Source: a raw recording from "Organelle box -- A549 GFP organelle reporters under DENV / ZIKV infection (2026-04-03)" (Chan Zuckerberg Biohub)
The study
Live A549 human lung adenocarcinoma cells, each well carrying one GFP-tagged organelle marker, were filmed in 3D on a spinning-disk confocal under four conditions: two uninfected replicate wells, dengue-infected and Zika-infected.

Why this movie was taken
It is one uninfected control field (well A1) among 35 fields with this marker (18 uninfected, 8 dengue, 9 Zika), collected so that infected and uninfected cells can be compared over time. No virus was added here. Left panel: GFP-tagged LAMP1, a lysosome marker, in grey; maximum projection that may not span the cells' full depth, gamma 0.7, brightest parts may saturate. Right panel: the same field in label-free phase, reconstructed from brightfield, one plane only, so the panels need not show the same depth. There are only 4 frames, at 0, 6, 12 and 18 h after filming began; cells may move, divide or detach unseen between frames. Scale 0.352 µm per pixel. Contrast is fixed; bleaching, drift and focus are uncorrected. The field was not chosen for any event and may be uneventful.

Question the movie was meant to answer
Without virus, how do the LAMP1-GFP signal (amount, distribution, differences between cells) and the cells' shape, number and spread compare across 18 h?

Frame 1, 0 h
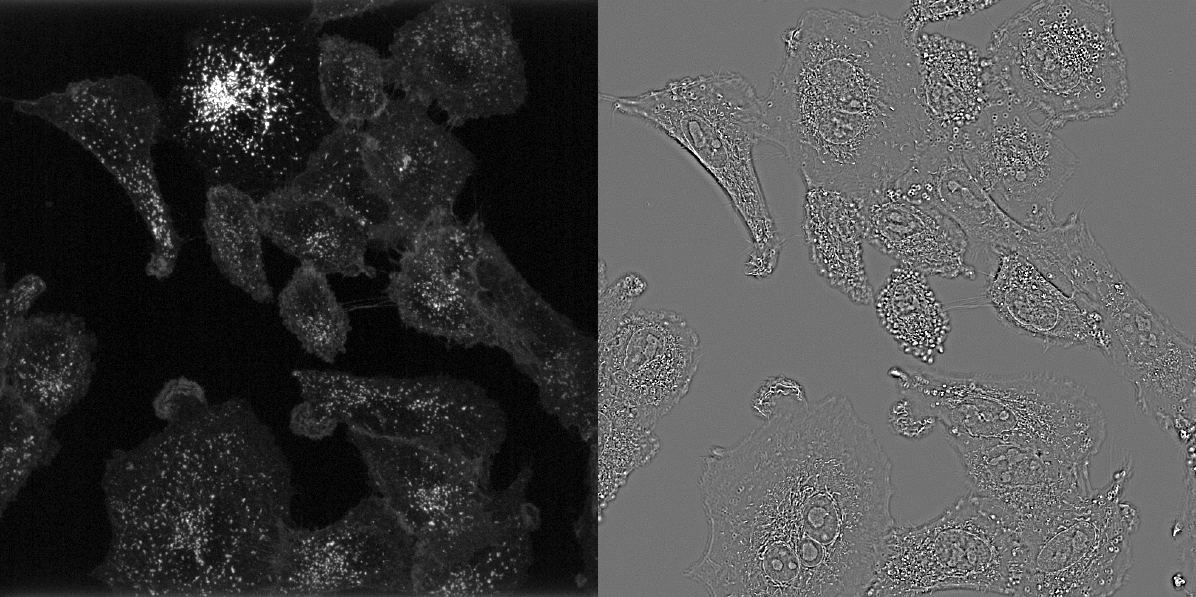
These uninfected A549 cells are spread on the substrate as a sparse, patchy layer covering about two-thirds of the field, and LAMP1-GFP marks their lysosomes and late endosomes. LAMP1 is a heavily glycosylated membrane protein that lines these acidic compartments, where endocytosed and autophagic cargo is degraded. In other cells, motors carry lysosomes along microtubules, inward with dynein and outward with kinesins, so their position reflects transport and nutrient state (PMC8938454). The series asks how much this pattern and the cells themselves vary without virus, the baseline for judging dengue or Zika effects.

Most cells hold many small, separate LAMP1 puncta over a faint haze that reaches the cell edge, probably reporter at the plasma membrane or in small carriers; in other cells, much new LAMP1 reaches lysosomes by way of the surface (PMC13193097). One well-spread cell is far brighter, its lysosomes massed beside the nuclear region with others radiating outward. It appears to hold two nuclei, each a gap in the LAMP1 signal. Its haze is weaker than its neighbours', so its reporter seems mostly lysosomal; higher expression or a larger lysosome pool could explain the brightness.

Cell shape varies as much. An elongated cell has a broad sheet and a narrow tail packed with lysosomes, suggesting polarised migration, though one frame cannot show direction. A very large, flat cell contains three nuclei of unequal size, perhaps from failed cytokinesis, faulty chromosome segregation or fusion. Compact, granular cells sit among flatter neighbours, and none is clearly in mitosis.

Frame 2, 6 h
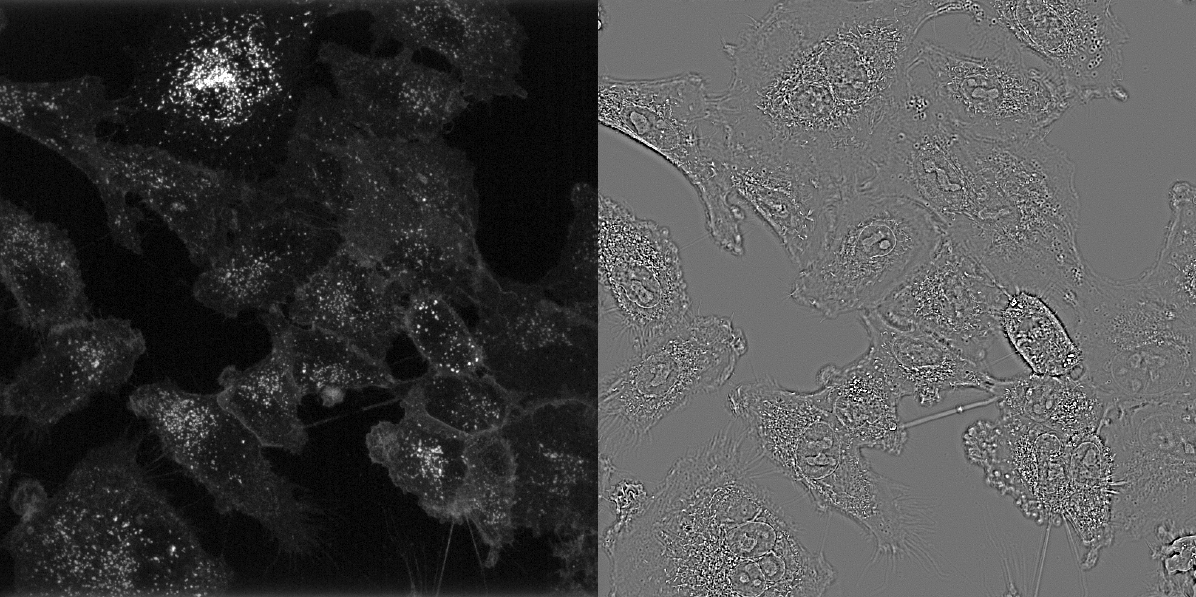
Over six hours the A549 cells have spread and moved, turning isolated cells into more continuous sheets with open gaps between them; coverage rises from about two-thirds to nearly four-fifths of the field. Many of the compact, granular cells near the centre have been replaced by flatter ones touching their neighbours, probably through actin-driven spreading and new contacts. The field also looks more crowded, but division and immigration cannot be separated here. Thin strands cross some gaps. Several look like retraction fibres, while one straight strand about 40 µm long with a bead midway could be a stretched late cytokinetic bridge or a membrane tether.

The elongated cell, if correctly followed, has carried its nucleus about 23 µm away from its tail, supporting polarised migration, though its front now lies outside the field. The tail has lost most of its lysosomal signal and keeps only a few dim puncta, so lysosomes probably moved forward into the cell body by transport or with the advancing cytoplasm. The very large cell still has at least three nuclei, so this was not a brief late-mitotic state.

LAMP1 remains punctate, with no general brightening or collapse. The bright cell is still the outlier, which favours a lasting difference in expression or lysosome load. Its lysosomes remain as widely spread as before, half of the signal lying within about 10 µm of its centre, and they surround two clearly outlined nuclei. One thicker, strongly outlined cell carries brighter puncta, perhaps because it is retracting or starting to round.

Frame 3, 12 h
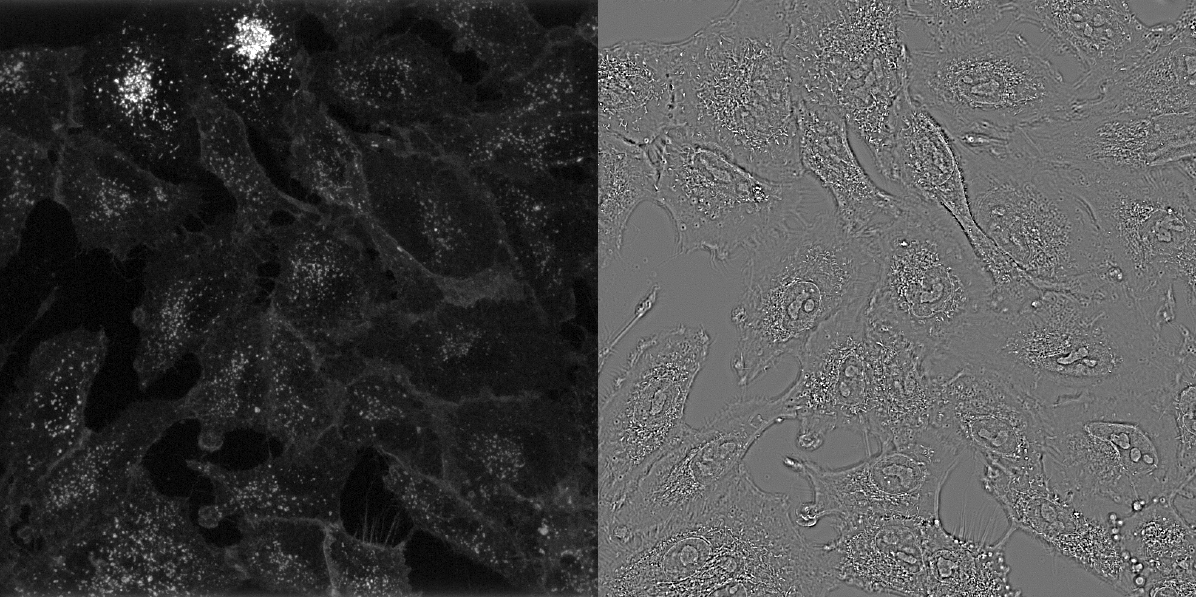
The brightest cell has probably divided or finished separating. Where one LAMP1-bright cell stood at 6 h, two neighbours now each carry a compact, bright lysosome cluster near the nucleus, with scattered puncta around it. Together they hold about as much LAMP1 signal as the single cell did, split roughly 40 to 60, and both share its unusually weak surface haze, as expected if existing lysosomes were shared out between daughters. That cell already seemed to have two nuclei at both 0 and 6 h, too long for ordinary cytokinesis. It may have been a binucleate cell that divided again, as human bronchial epithelial cells can (PMC5355243), or two closely apposed sisters that moved apart. No mitosis was caught, and a second bright cell migrating in, though less likely, cannot be excluded. Half of each cluster's signal now lies within about 6 µm of its centre, against 10 µm before; smaller cells account for some of this, and dynein-driven gathering near the centrosome could account for the rest.

Elsewhere the cells have spread and rearranged into a more continuous layer that covers more than nine-tenths of the field. They have closed much of the former central gap, while fine strands still span small holes between neighbours, probably retraction fibres or adhesions under tension. The field is again more crowded. The thick, outlined cell is no longer recognisable, so its fate is unknown. Most cells keep dim, separate puncta, so baseline LAMP1 differences between cells persist without virus. Rounded blebs at one edge could mark local cell damage.

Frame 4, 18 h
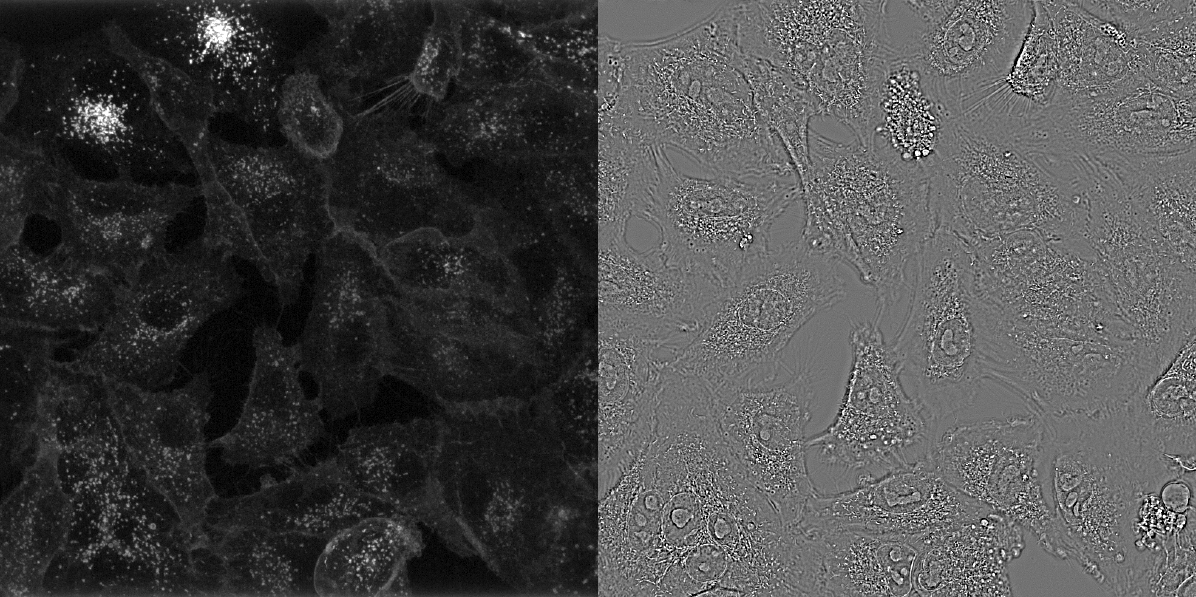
The uninfected layer keeps remodelling rather than simply filling in. Cells at one side have spread across most of a large gap, leaving a small hole, while cells near the centre have pulled apart and reopened space there. Total coverage barely changes, so closing and reopening nearly balance, as expected if contraction and migration keep competing with adhesion.

A few cells have become compact. One near the bright pair is densely granular with a knobbly edge and raised LAMP1 haze, and another trails straight retraction fibres. Their thicker shape could concentrate the haze. Retraction, pre-mitotic rounding or, for the knobbly cell, early death are all possible. At the edge where blebs lay at 12 h, a coarse, granular body beside a large round vacuole carries little LAMP1 signal and is probably a dying cell or its remains.

Both LAMP1-bright cells persist, their lysosomes still packed near the nucleus, which supports a stable, probably inherited difference. The large multinucleate cell still has at least three nuclei, with lysosomes now gathered among them. Most other cells keep dim puncta, somewhat fainter than at 0 h, which could reflect bleaching or flattening. So across 18 h LAMP1 differs more between cells than over time.

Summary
Uninfected A549 cells keep many LAMP1-bearing lysosomes and late endosomes while they migrate, spread and change neighbours. At 0 h they form a sparse layer of flat and compact cells, most with dim, scattered puncta and a faint haze, probably reporter at the surface or in small carriers. One cell is far brighter, its lysosomes massed beside the nuclear region and radiating outward.

Cells cover about two-thirds of the field at 0 h, nearly four-fifths at 6 h and more than nine-tenths at 12 and 18 h. By 18 h one gap has nearly closed while space has reopened near the centre, so contraction and migration still compete with adhesion. An elongated cell that moved away from its tail by 6 h also lost most lysosomes from that tail.

Two bright cells replace the one by 12 h and remain at 18 h with compact perinuclear clusters; together they carry about the original cell's signal. That cell seems to hold two nuclei at both 0 and 6 h, so either a binucleate cell divided or two sisters separated late. In other cells, dynein gathers lysosomes this way (PMC8938454). A few cells are compact, granular or blebbing late on.

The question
The movie answers this partly. LAMP1 stays punctate in all four frames, with no field-wide brightening or collapse. Differences between cells exceed changes over time: the bright cell at 0 and 6 h and the bright pair at 12 and 18 h far outshine their neighbours. Ordinary cells' puncta become modestly dimmer and sparser per area, mostly by 12 h. Other uninfected fields also show sparser, dimmer LAMP1 as cells spread, so bleaching or flattening is as likely as lysosome loss. Distribution ranges from scattered to tightly perinuclear. The bright cell is no more compact at 6 h than at 0 h; the pair is, at 12 h, with half of each cluster's signal within about 6 µm instead of 10 µm.

Cells flatten, and number rises from roughly 20 to roughly 30 between 0 and 12 h; by 18 h the layer remains crowded but has rearranged gaps. Division, immigration and loss cannot be separated at 6 h intervals. Small intensity changes are unreliable with bleaching and focus uncorrected, and one field cannot define the uninfected baseline.

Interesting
1. The bright cells combine strong lysosomal LAMP1 with weak haze, and the trait seems to persist in a probable daughter pair. A field in the other uninfected well also holds two neighbouring bright, haze-poor cells for 18 h, their lysosomes switching between clustered and scattered. They may overexpress the reporter, sort it differently or own more lysosomes. I am confident of the phenotype and moderately confident of inheritance. Filming every 10 minutes would test lineage; LysoTracker and antibody to total LAMP1 would separate lysosome load from reporter level.

2. The large flat cell, if the same cell throughout, stays multinucleate for 18 h, with three nuclei at the start and at least three at the end, when lysosomes gather among them. Failed cytokinesis, faulty segregation or fusion could produce it, and multiple centrosomes might share lysosome positioning. Multinucleation is fairly sure, its origin unknown. DNA, membrane and centrosome labels with frequent imaging would test this.

3. The knobbly, compact cell at 18 h has strong LAMP1 haze but few distinct puncta. Greater thickness could explain this, as could early death or lysosome fusion with the plasma membrane. My confidence in any cause is low. Annexin V, a caspase reporter and surface staining for LAMP1 in unpermeabilised cells, with full-depth stacks, would discriminate.

